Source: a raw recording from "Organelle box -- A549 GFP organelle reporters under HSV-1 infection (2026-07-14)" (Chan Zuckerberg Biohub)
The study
Live A549 human lung adenocarcinoma cells, each well carrying one GFP-tagged organelle marker, were left uninfected or infected with mCherry-tagged herpes simplex virus 1 (HSV-1) at MOI 3 and imaged on a spinning-disk confocal every 3 h.

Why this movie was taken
It is one of 32 infected fields (wells C4, D4) filmed with this marker, alongside 18 uninfected fields (wells A4, B4), so that organelle, cell shape, virus signal and nuclei can be followed together. This field is from infected well D4; nobody chose it for what it shows. Top left: GFP-MAP1LC3B, an autophagosome marker (maximum projection, perhaps not the cells' whole depth). Top right: label-free phase, one plane. Bottom left: viral mCherry, which fills infected cells, one plane. Bottom right: Hoechst (DNA), one plane. Six frames, at 0, 3, 6, 9, 12 and 15 h after virus was added; 0.351 µm per pixel. Contrast is fixed, gamma is 0.7 and the brightest parts can saturate. Bleaching, drift and focus are uncorrected, and cells can move, divide or detach unseen between frames.

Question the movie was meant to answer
Do the GFP-MAP1LC3B signal, cell shape, viral mCherry and nuclei change over 15 h after HSV-1 is added, and if so when and in which cells?

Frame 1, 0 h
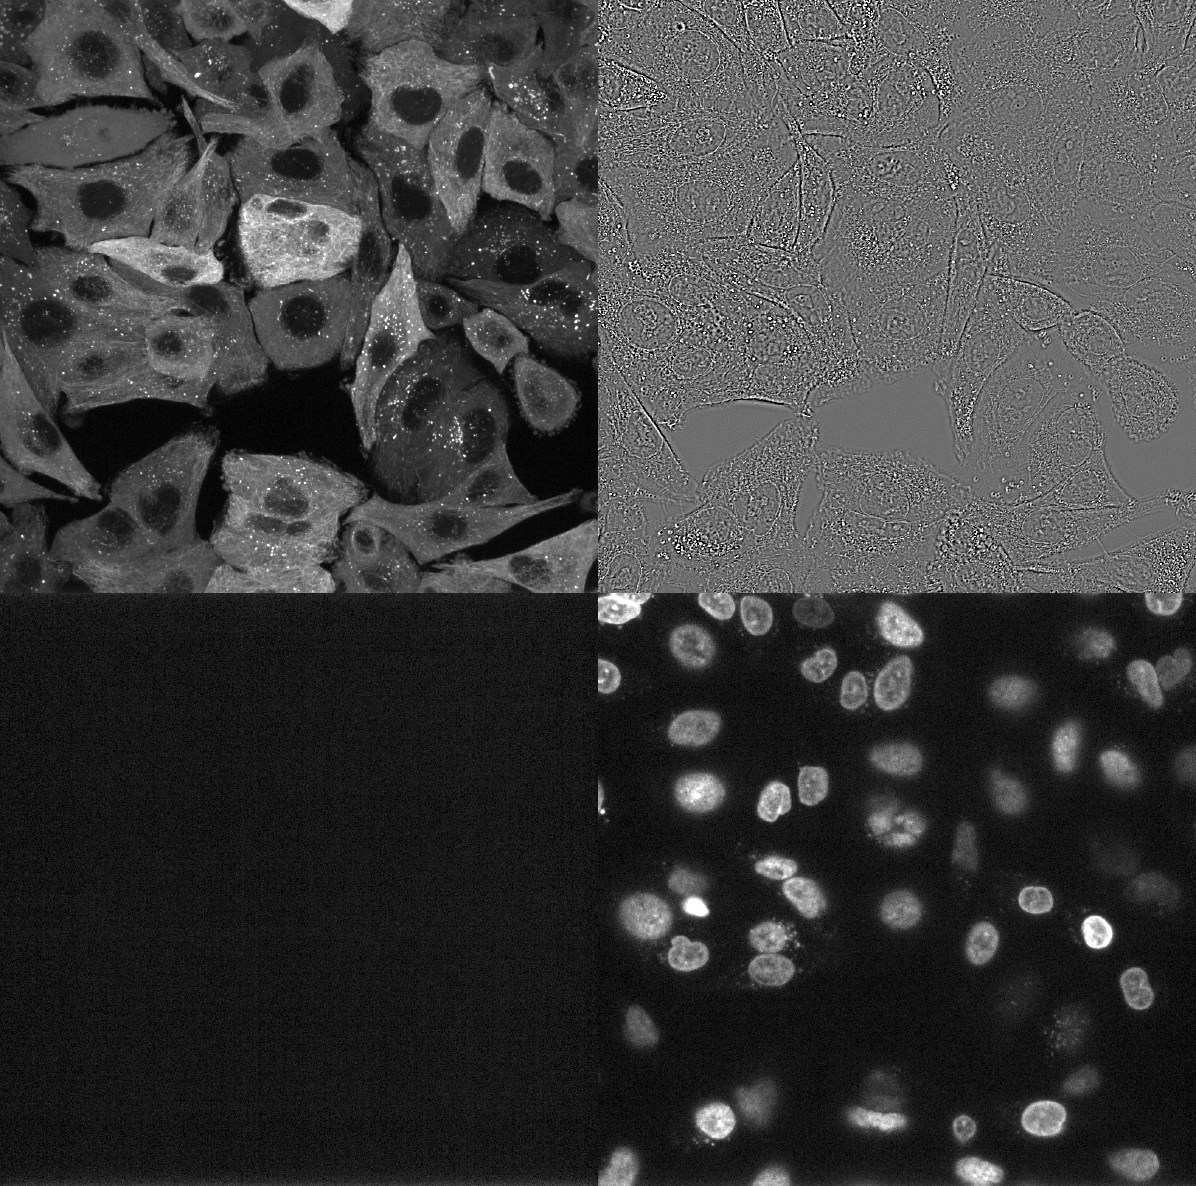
These A549 cells form a spread, nearly confluent epithelial-like sheet, and at 0 h they show no sign of viral gene expression: mCherry is at background everywhere. That is expected, because incoming HSV-1 must fuse with the cell, travel along microtubules to the nucleus and begin transcription before new fluorescent protein can accumulate. At MOI 3, about 95% of cells should receive at least one infectious particle if particles land randomly, though timing may differ from cell to cell.

GFP-LC3B reports autophagy by changing location. The soluble form is diffuse, whereas LC3 lipidated onto autophagosome membranes forms puncta. Here most of it is diffuse in the cytoplasm and weaker over nuclei, with expression varying widely between cells. Some cells already hold many puncta, notably the large, dim cells beside the gap, so a basal pool exists before infection. Puncta alone cannot separate faster formation from slower lysosomal clearance, and in known work HSV-1 ICP34.5 restrains autophagy by binding Beclin 1.

Phase shows flat, adherent cells, some bordering open gaps. Hoechst shows mostly oval nuclei with textured chromatin; a lobed or fragmented nucleus and a small, very bright, probably pyknotic one show that some abnormality predates any viral effect.

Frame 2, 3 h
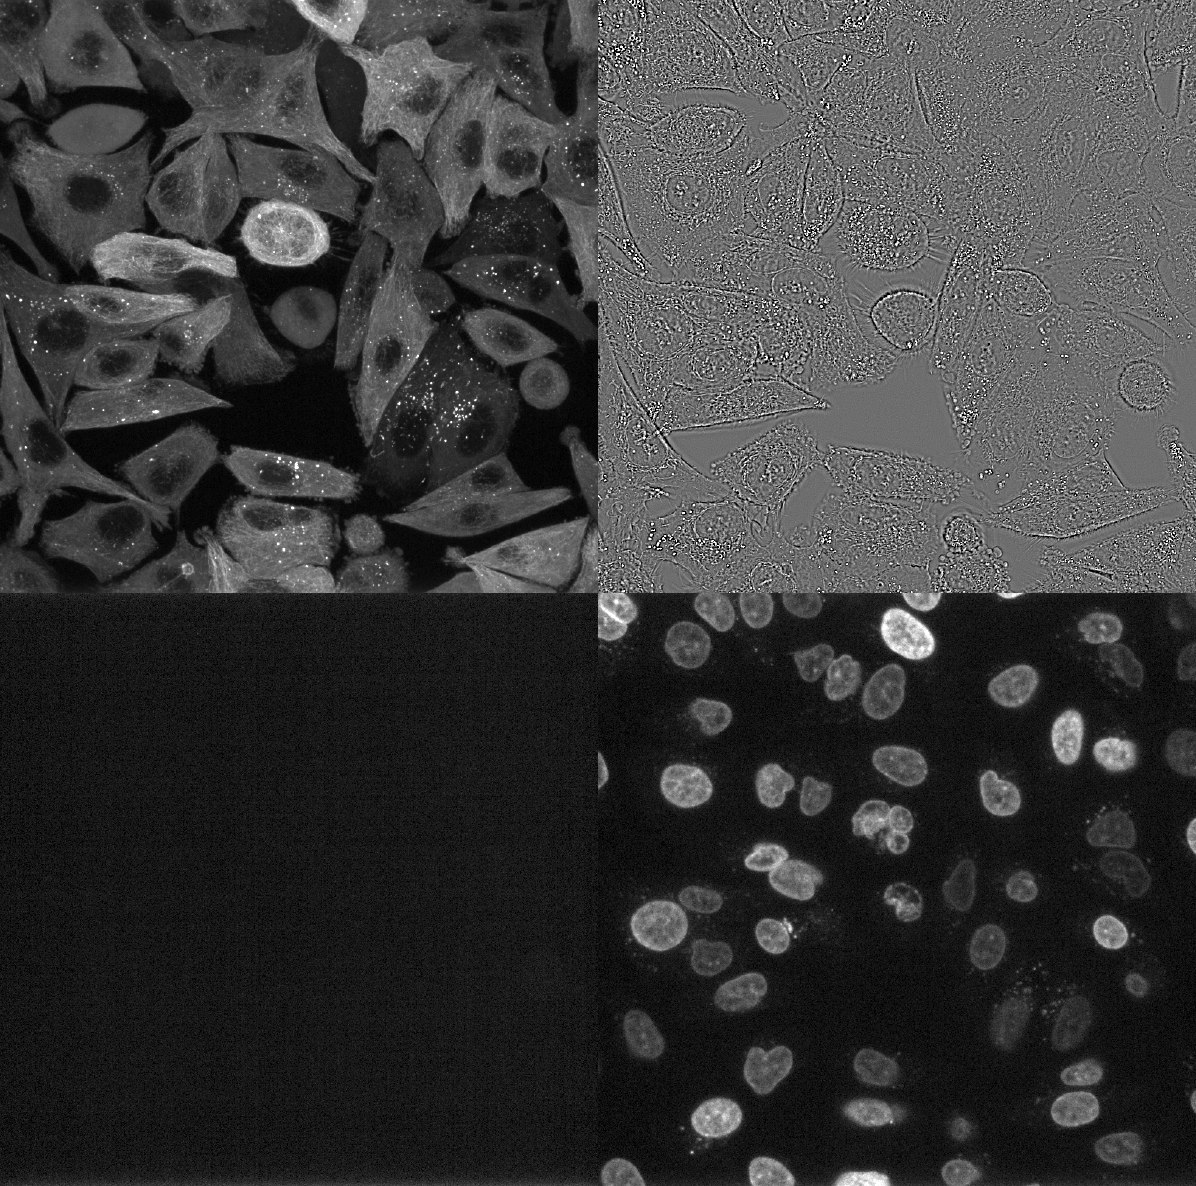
The cells are pulling in and loosening their contacts before viral reporter can be securely detected. Cell cover falls from about 89% to 84%, gaps widen, many cells become narrow or angular, and a few round up. The brightest GFP-LC3B cell shrinks to a compact oval that leaves thin retraction fibres attached; its nucleus was already in pieces and still is, so this does not look like mitotic rounding. The cell just below it also rounds, and its formerly even chromatin becomes patchy, which could be stress or an early response to virus.

mCherry remains at background almost everywhere. One small round cell beside the large dim cells may sit just above it, but a shrunken uninfected cell can look as bright, so this is not secure onset. Entry or early viral transcription may already be under way. Uninfected cells imaged the same way spread over this interval, so imaging alone does not cause the contraction; early infection or the inoculum probably does.

LC3B shows no field-wide shift to puncta. They become fewer, as they also do in uninfected wells, so this early fall is not specific to virus. The lens-shaped cell loses the few it had. The large dim cells keep their perinuclear clusters, while one shrunken cell beside the gap has larger, brighter puncta, possibly from autophagosome accumulation or crowding. Nuclei look sharper, probably from focus, so finer chromatin changes cannot be judged.

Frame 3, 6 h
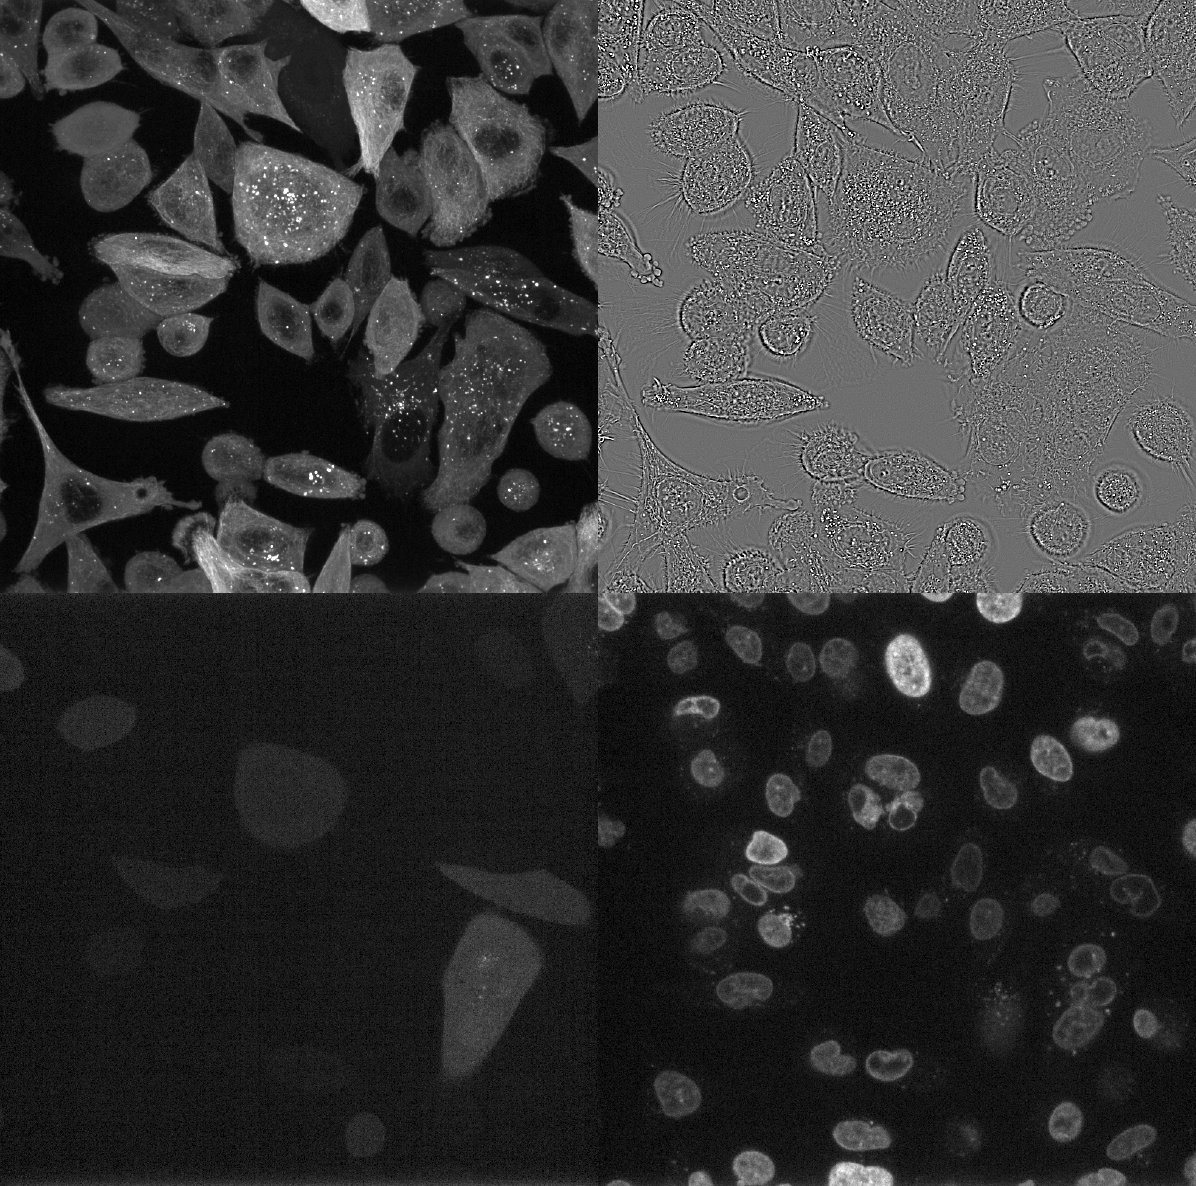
Viral gene expression is now detectable: mCherry accumulates weakly in roughly ten cells, so the first reporter signal appears between 3 and 6 h, unevenly across the sheet.

Some infected cells have probably fused. Near the large dim cells, one broad body with even mCherry and LC3B now holds about four nuclei where separate cells lay before. The compact bright cell seems to have merged with its upper neighbour, as its lobed nucleus and another share one outline, diluting its GFP. HSV-1 surface glycoproteins can drive such fusion; respreading or overlap remains possible.

Chromatin is pushed to the rim in some mCherry-positive nuclei, consistent with growing viral replication compartments.

Contraction has sped up, and many cells are round, including mCherry-negative ones, which may be infected below detection or stressed. LC3B puncta are abundant in both probable fusions and large in the shrunken gap-side cell, yet an mCherry-positive lens-shaped cell has almost none. Accumulation is therefore not uniform, and fusion may pool existing puncta.

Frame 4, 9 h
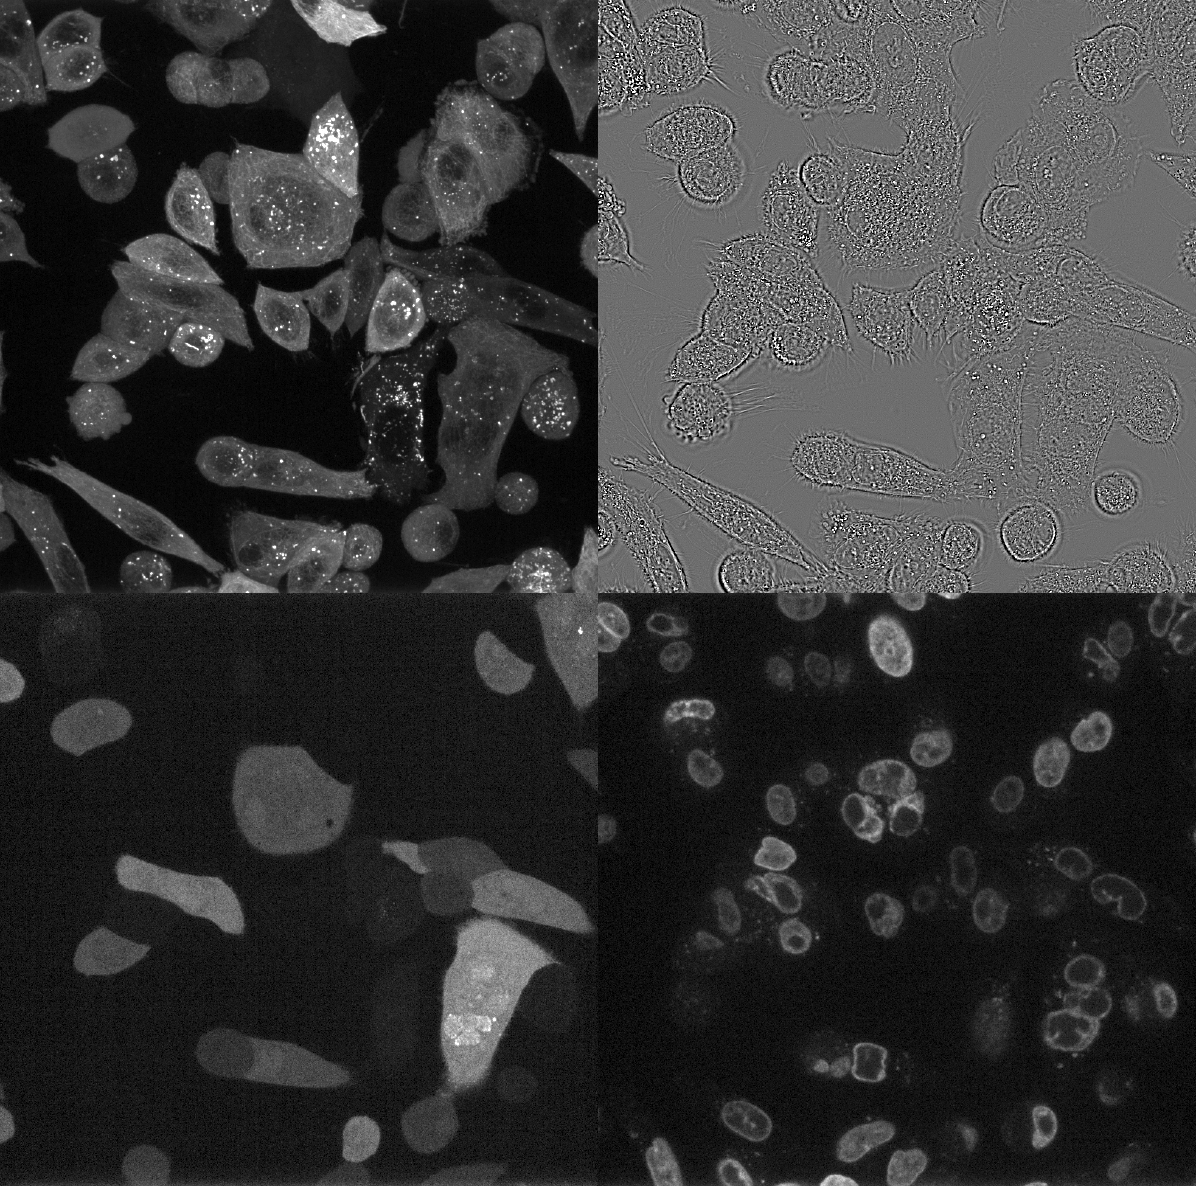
Viral expression is now strong but asynchronous: mCherry rises steeply in cells already positive at 6 h and appears in several others. The multinucleate body is brightest, with granular mCherry over nuclei whose chromatin is pushed to the rim, as expected of growing replication compartments. Both probable fusions keep even mCherry around several nuclei, strengthening that reading. By contrast, a sharp mCherry step divides two touching cells below the gap, so their cytoplasms have not mixed.

LC3B now diverges between cells. In the multinucleate body and its elongated neighbour, puncta become fewer or dimmer; the lens-shaped positive cell still has almost none. Large, bright puncta instead accumulate in several cells with little or no mCherry, including one rounded cell containing a bar-like LC3B structure and a ring-like nucleus, perhaps infected below detection. Viral restraint of autophagy in advanced infection could explain this, but the diffuse GFP also dims in the multinucleate body, so host shutoff, spreading or bleaching may contribute. Flux remains unknown.

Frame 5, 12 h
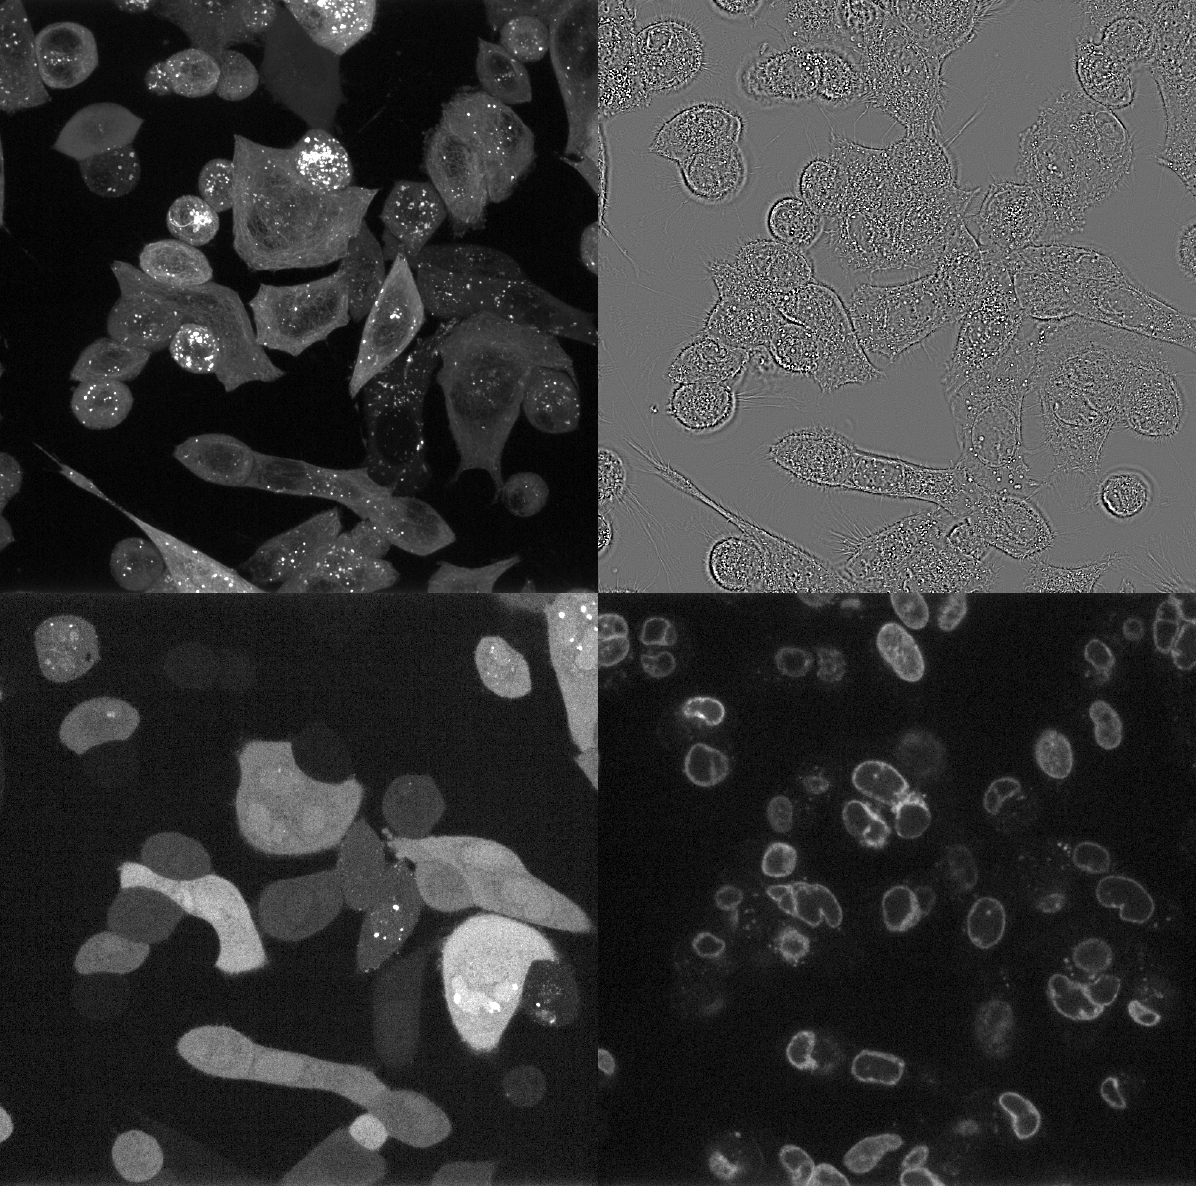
Infection is now broad, and viral expression still climbs. mCherry rises further in the early cells and turns on in several later ones, so that about four in five nuclei now lie in mCherry-positive cells and the asynchrony looks largely like delay. It concentrates over several nuclei in the upper fused body, and many more nuclei have hollow interiors with chromatin at the rim, consistent with expanding replication compartments. Bright mCherry foci, possibly viral assemblies or vesicles, appear in a few cells.

The two touching cells below the gap now carry nearly equal mCherry, but this does not show fusion: a boundary still separates them in GFP-LC3B and mCherry, and signal falls along the second cell towards its far end rather than being uniform. The dimmer cell has more probably caught up on its own.

LC3B puncta decline in the upper fused body as mCherry rises, their share of its area roughly halving, and in two neighbouring cells that have just turned positive. This supports viral restraint, although those neighbours also respread, and changed clearance is possible. Conversely, a cell with barely detectable mCherry rounds up packed with bright puncta. The pattern is not absolute, since some weakly positive cells keep many.

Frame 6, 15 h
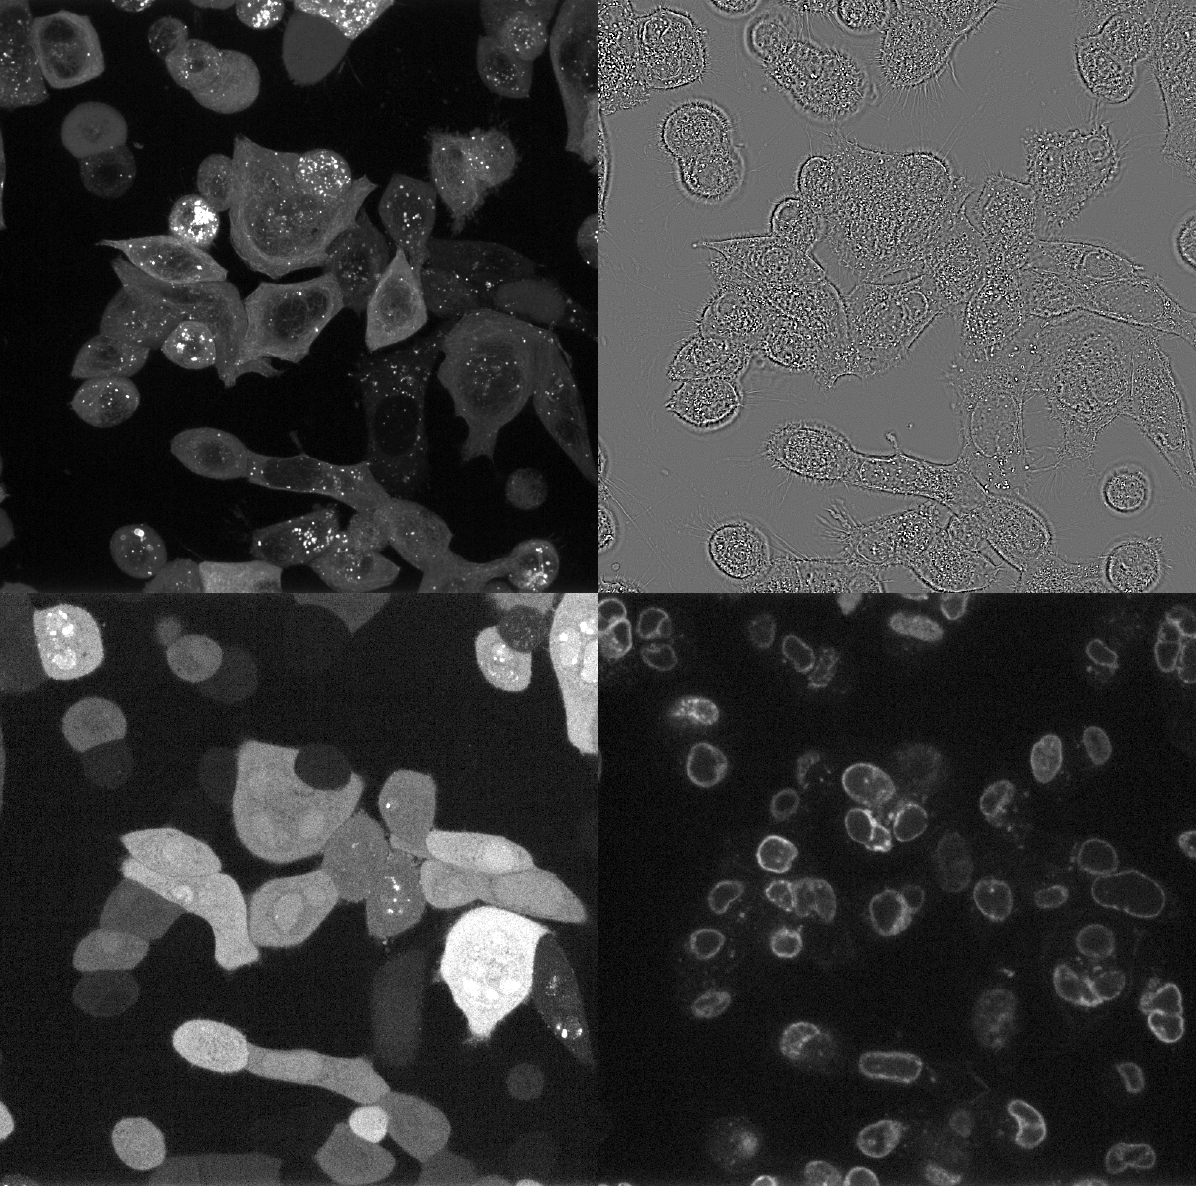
Viral expression keeps climbing at 15 h, mainly because late cells catch up. Several that were faint at 12 h, including a rounded cell that respreads into a spindle, brighten about fourfold; in some the mCherry is clearly stronger over the nucleus, but in the spindle it is nearly even. Chromatin lies at the rim in most nuclei, and one kidney-shaped nucleus swells into a large oval, consistent with expanding replication compartments. Uninfected nuclei at the same age rarely look hollow, so this is not simply Hoechst or imaging time. Infected cells still retain their mCherry, so most have not lysed.

A sharp, roughly twofold mCherry step separates the two touching cells below the gap, so their cytoplasms are not shared and each accumulates reporter independently. The two multinucleate bodies stay uniform.

LC3B puncta thin out in a respreading cell as its mCherry triples, again fitting viral restraint. The puncta-packed cell's LC3B also dims while its mCherry, though still weak, about doubles, so late onset of infection could contribute, as could clearance, shape or focus. The bar-bearing round cell stays bright without clear mCherry, leaving its infection unproven. Contraction of another mCherry-negative cell likewise leaves stress or undetected infection possible.

